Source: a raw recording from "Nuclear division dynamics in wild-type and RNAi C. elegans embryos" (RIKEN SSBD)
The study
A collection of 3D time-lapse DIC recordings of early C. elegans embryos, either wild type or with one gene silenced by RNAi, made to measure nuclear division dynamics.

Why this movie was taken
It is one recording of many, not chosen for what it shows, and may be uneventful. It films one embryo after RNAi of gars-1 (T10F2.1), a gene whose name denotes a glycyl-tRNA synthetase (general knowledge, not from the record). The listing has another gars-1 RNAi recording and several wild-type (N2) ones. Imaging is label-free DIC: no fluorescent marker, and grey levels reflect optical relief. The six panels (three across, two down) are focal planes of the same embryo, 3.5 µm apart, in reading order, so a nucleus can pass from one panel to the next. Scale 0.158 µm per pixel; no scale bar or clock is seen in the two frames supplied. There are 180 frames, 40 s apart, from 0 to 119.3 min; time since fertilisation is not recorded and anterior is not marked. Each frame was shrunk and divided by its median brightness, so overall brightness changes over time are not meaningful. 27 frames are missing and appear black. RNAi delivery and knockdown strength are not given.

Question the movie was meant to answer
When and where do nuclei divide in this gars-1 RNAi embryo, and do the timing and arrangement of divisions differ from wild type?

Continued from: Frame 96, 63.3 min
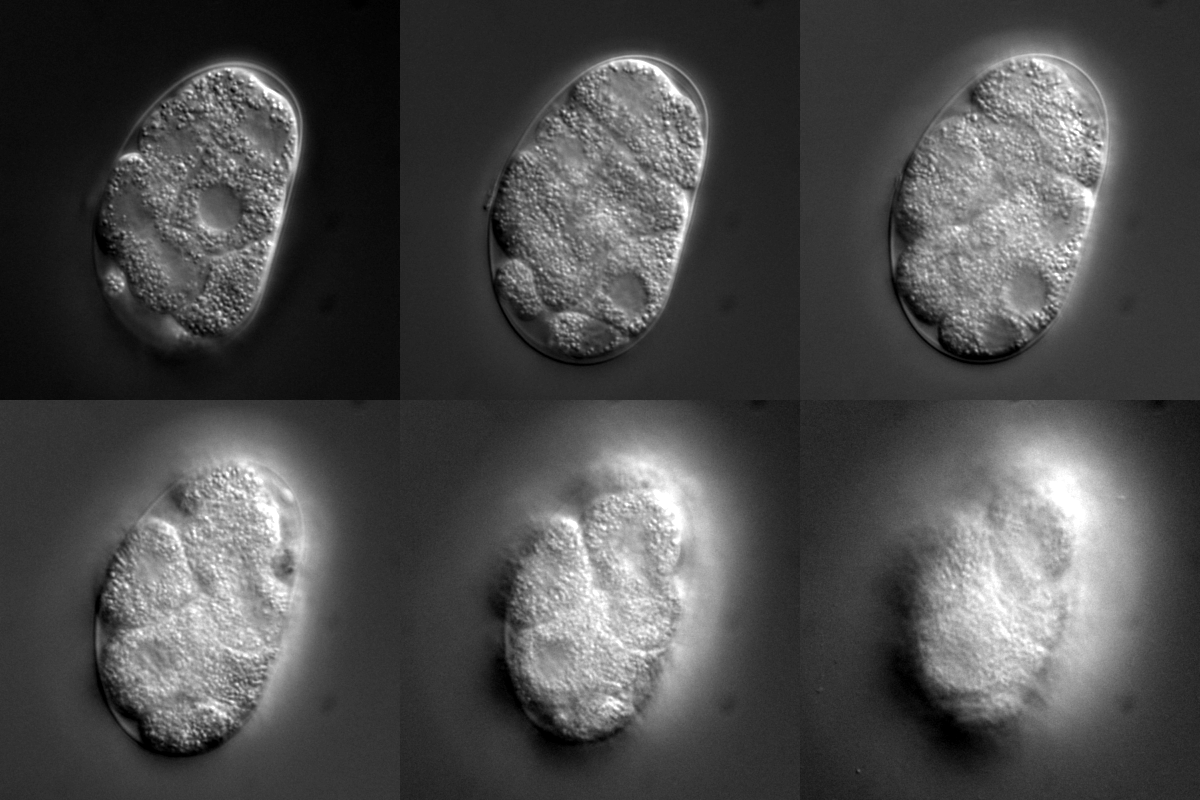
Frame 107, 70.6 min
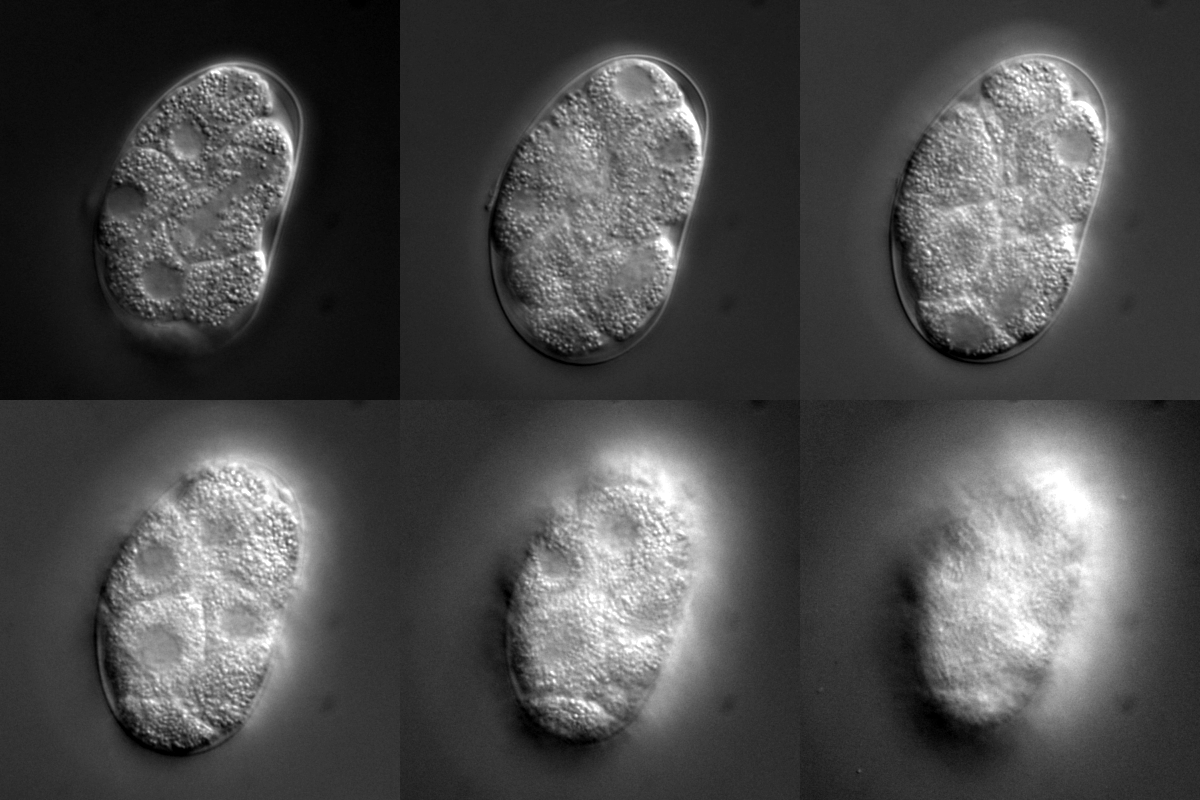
The four AB granddaughters have become eight cells, making a 12-cell embryo, and MS and E are now following into mitosis. AB-daughter nuclei re-form by about 66.6 min, and eight can be counted across the planes by 70.6 min. The small posterior lobe flattens by about 65 min and the deep cleft closes, as mitotic rounding probably relaxes, and a cell that is probably an ABpr daughter fills the shallow posterior gap.

MS keeps a sharp nucleus through 66.6 min, then it turns ragged by 68.0 min and becomes an oblique, stretched yolk-poor zone by 69.3-70.6 min, fitting nuclear envelope breakdown and a spindle. E follows: its nucleus is still a disc at 69.3 min but a diffuse clear zone by 70.6 min. A notch deepens between them at the embryo's edge, probably through rounding; neither has visibly divided.

C and P3 keep outlined nuclei, so the lineage order holds. MS breaks down about 20-21 min after EMS, longer than the AB cycle, as expected in wild type.

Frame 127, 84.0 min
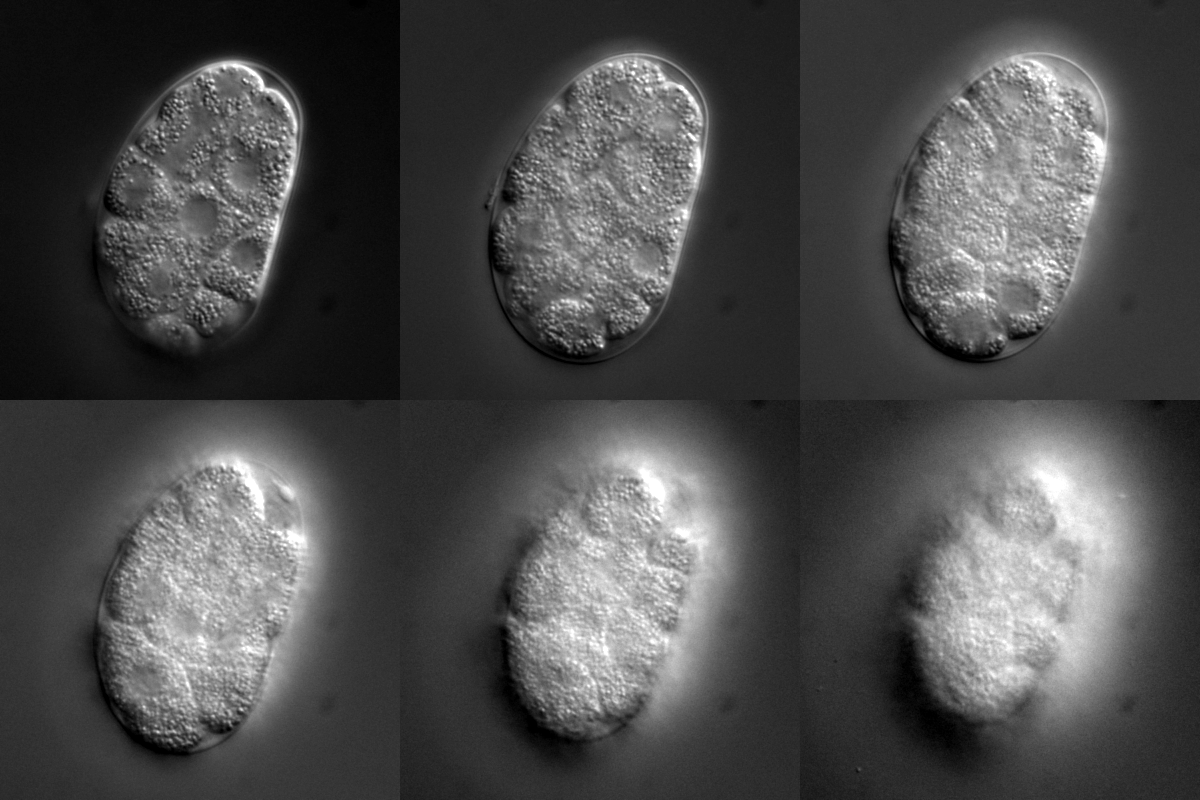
The endoderm and mesoderm precursors finish dividing, C follows, and the AB cells then begin their next synchronous round. By 72.0 min boundaries split both MS and E: MS's two daughters have small nuclei that are distinct discs by 74 min, and deep outer clefts set off a more anterior Ea from an Ep lying beside P3.

C's nucleus is still a disc at 72.6 min, fades at about 74 min and is lost by 75.3 min; two rounded daughter cells occupy its place by 81.3-82.0 min. These would bring the embryo to about 15 cells.

The eight AB nuclei are mostly outlined until about 82.0 min, but by 84.0 min most have become diffuse, yolk-poor patches, so their envelopes are probably breaking down. The margin becomes lobed and an anterior gap opens, probably through mitotic rounding. MS and E daughters keep sharp nuclei, so the AB clock stays separate. P3's nucleus turns ragged by 84.0 min, but it has not divided.

AB breakdown comes about 21 min after the last, against 18-19 before. Four wild-type recordings lengthen to only 16-18 min at this step, so this embryo remains slower. Gastrulation is not visible.

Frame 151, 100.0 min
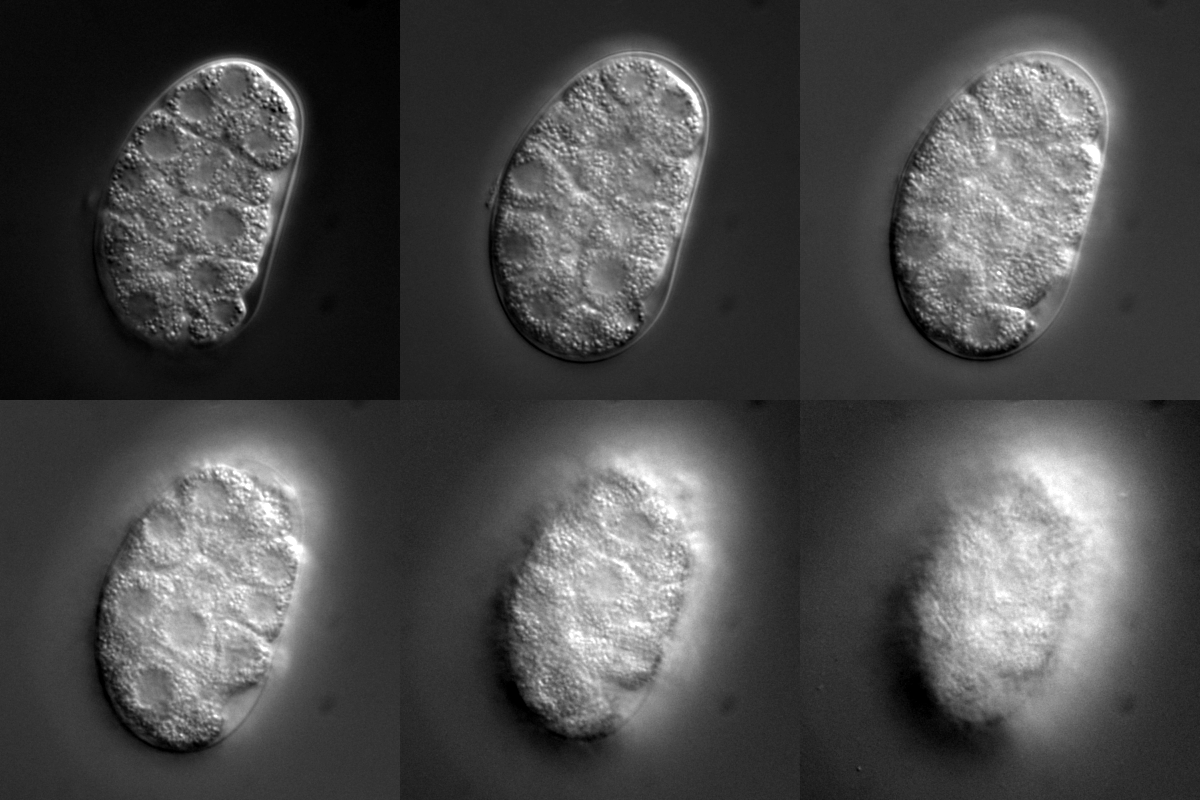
The AB lineage completes its synchronous round, P3 divides, and MS's daughters then divide, taking the embryo from about 15 to about 26 cells. The diffuse AB mitotic zones of 84.0 min give way to clear nuclei by about 89-92 min, smaller and more numerous across the planes. The anterior gap closes and the margin smooths, probably as mitotic rounding relaxes. These nuclei remain outlined at 100.0 min, so most AB cells are in interphase or prophase.

At the posterior pole, P3's clear zone broadens at 85.3 min and a cleft splits the cell by 86.0-86.6 min. Both daughters stay visible side by side, one shallower beside Ep with a small nucleus by 88.0 min; they fit P4 and D.

The central MS daughter's nucleus turns ragged at 94.6-95.3 min, and an elongated zone runs along the long axis at 96.0-96.6 min, fitting a spindle. Its anterior sister loses its nucleus about a minute later, by 96.6 min. The two large nuclei followed from Ea and Ep persist, as expected for their slower cycle. A new posterior gap opens beside them, but ingression is not established. Divisions continue after gars-1 RNAi without evident arrest.

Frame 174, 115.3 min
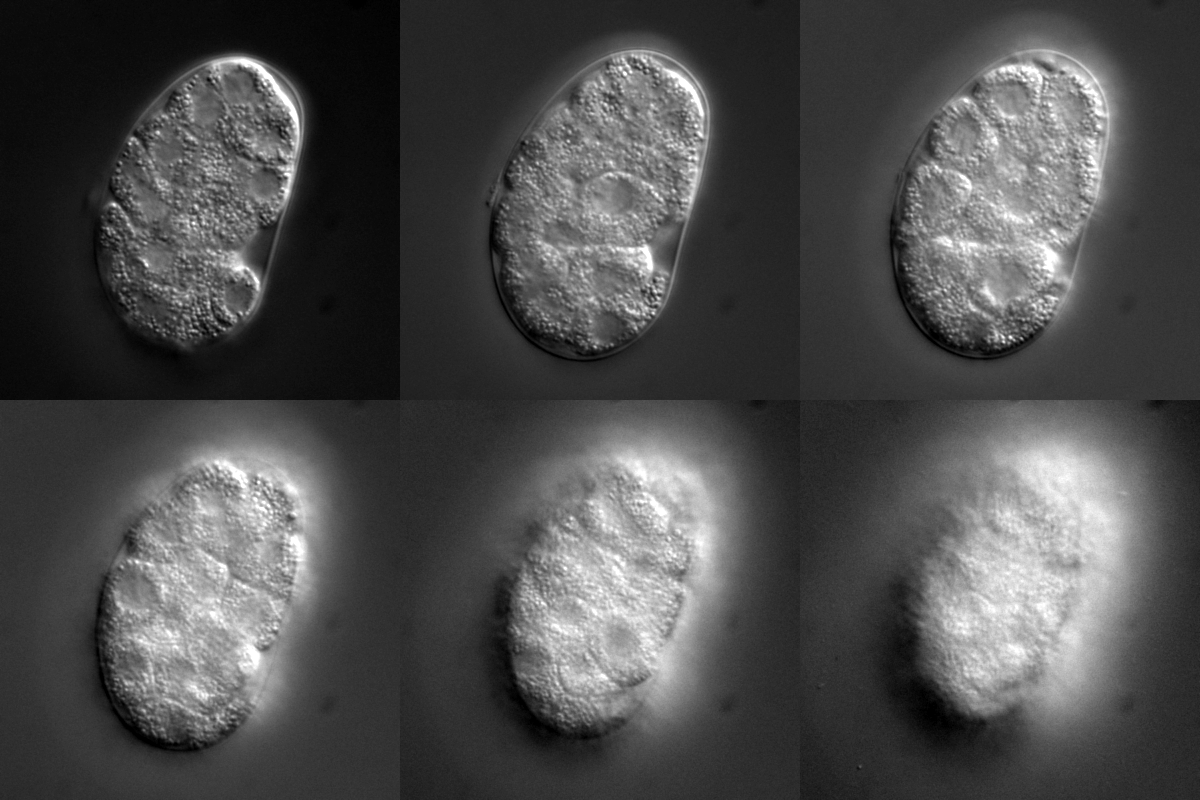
The AB-derived cells complete a longer interphase and probably begin their next mitotic wave. Most of their nuclei stay outlined through about 113 min. By 114.6-115.3 min several shallow anterior nuclei have become diffuse, ragged yolk-poor patches, and three cells along one anterior edge have rounded into distinct lobes, probably as mitotic cortical tension rises. No completed AB division is resolved.

This places AB breakdown roughly 30-33 min after the last wave, against about 21 before. Wild-type cycles also lengthen here, but four recordings from the same collection do so only to about 25-29 min.

Posteriorly, the two large nuclei followed from Ea and Ep move inward. Ea's leaves the shallowest plane between about 105 and 112 min and settles roughly one 3.5 µm plane deeper, while granular cytoplasm takes its place at the surface. The gap beside the embryo becomes a deep wedge, continuous with the sharp boundary between the two cells, and the small neighbouring cell, probably P4, rounds up. In wild type, Ea and Ep begin internalising at the 26-cell stage (PMC3583717), so early gastrulation is plausible; yet a nucleus can sink within its cell, rounding could open the wedge, and no cell is seen being covered by neighbours.

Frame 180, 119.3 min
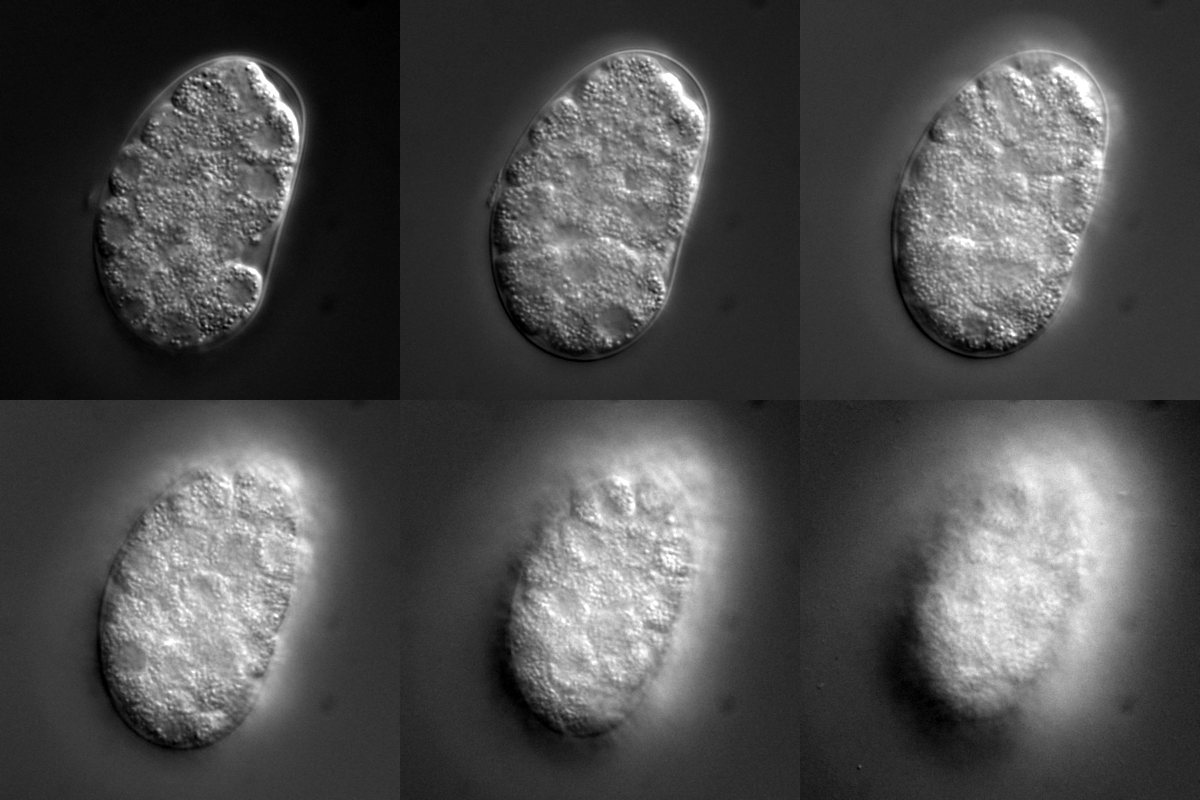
The AB-derived cells are carrying their mitotic wave into division, which supports the mitotic entry inferred at 115.3 min. The three rounded lobes along one anterior edge lose their large clear centres by about 118.0 min, and narrower cells separated by inward-running boundaries replace them, fitting spindle elongation and cytokinesis. By 119.3 min small yolk-poor patches appear among the smaller cell profiles, probably re-forming daughter nuclei, although individual pairs cannot be traced.

The endoderm precursors seem to join in. The large central cell, probably Ea, loses its nucleus between 116.6 and 118.0 min, and the large nucleus just posterior to it, probably Ep's, is sharp until 118.0 min and ragged by 119.3 min. That is about 47 min after E broke down, the long interphase expected of this lineage, although a focus shift could contribute.

The posterior wedge closes in middle planes and persists only shallowly beside the small round cell, probably P4, whose nucleus stays intact. Neighbours reshaping during division may fill it; ingression remains unproven.

The recording ends with divisions continuing and no arrest after gars-1 RNAi, but with every AB round later than in wild-type recordings; weak knockdown or maternal GARS-1 could explain the mildness, and a cooler stage could explain the lag.

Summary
Maternally supplied machinery drives this embryo's rapid divisions, while polarity makes its daughters unequal in size and cycle timing. At 0 min the zygote was in pseudocleavage with separate pronuclei, which met posteriorly by 4.0 min, then centred and rotated onto the long axis by about 8.7 min. The first cleavage (furrow seen from 12.7 min, complete by 14.0 min) produced a larger AB and smaller P1. By 22.0 min AB had rounded around an enlarged nucleus, and it entered mitosis about 2 min before P1.

After the four-cell stage, nuclear breakdown followed lineage order: ABa and ABp at about 43 min, EMS by 48 and P2 near 51. P2's unequal cleavage completed the eight-cell arrangement, and the embryo rolled inside its eggshell. AB waves followed near 62 and 83 min, with MS, E and C dividing between them and P3 at 86.0-86.6 min. MS's daughters divided near 96 min. A further AB wave began by 115 min, and Ea and Ep probably entered mitosis as the recording ended. Dynein, cortical actomyosin and cell contacts probably drove these movements, but DIC does not show them.

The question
The movie shows clearly when and where early nuclei divide: AB before P1, the AB pair before EMS and P2, then the AB granddaughters before MS, E, C and P3. Order, size asymmetry and arrangement match wild type, with no arrest.

Timing differs modestly. Successive AB-lineage mitoses from AB onward came about 16, 19 and 21 min apart, then 30-33 min, against about 13-15, 14-15, 16-18 and 25-29 min in four wild-type recordings of the collection. The other gars-1 RNAi recording ran within or close to that wild-type range (about 15, 15, 18 and 27 min). So this embryo is slower, but the slowing is not reproduced. It already affects the AB cycle, which suits a lower temperature as well as GARS-1 loss, and neither temperature nor knockdown is recorded. A normal-looking pattern may reflect weak RNAi or maternal GARS-1, so it does not show that GARS-1 is dispensable.

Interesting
1. The eight-cell embryo rolls about its long axis, mostly between about 50 and 60 min, inside a stationary eggshell. Shallow and deep cells drift in opposite directions; one wild-type recording shows a similar drift at this stage and others weaker ones, so it is probably not a gars-1 effect. Chiral cortical flow, ABpl migration or passive settling could drive it. Tracking nuclei and cortical myosin in uncompressed embryos would separate these.

2. A small lobe enters the posterior gap as the AB granddaughters divide (about 63 min) and has flattened by about 65 min. It could be a pressure-driven bleb or an extension, probably from ABpr or C. I am confident that it is transient, but unsure which cell makes it. Membrane and F-actin markers, with mild myosin inhibition, would test this.

3. Ea's nucleus sinks by about one focal plane between about 105 and 112 min while a posterior wedge deepens beside Ea, Ep and a rounding cell that is probably P4; the wedge partly closes by 119.3 min. It could be early gastrulation, which starts at 26 cells in wild type (PMC3583717), or nuclear movement and mitotic rounding. Covering by neighbours is not seen, so confidence in ingression is low to moderate. An endoderm reporter with membrane and apical myosin markers, followed for longer, would decide.

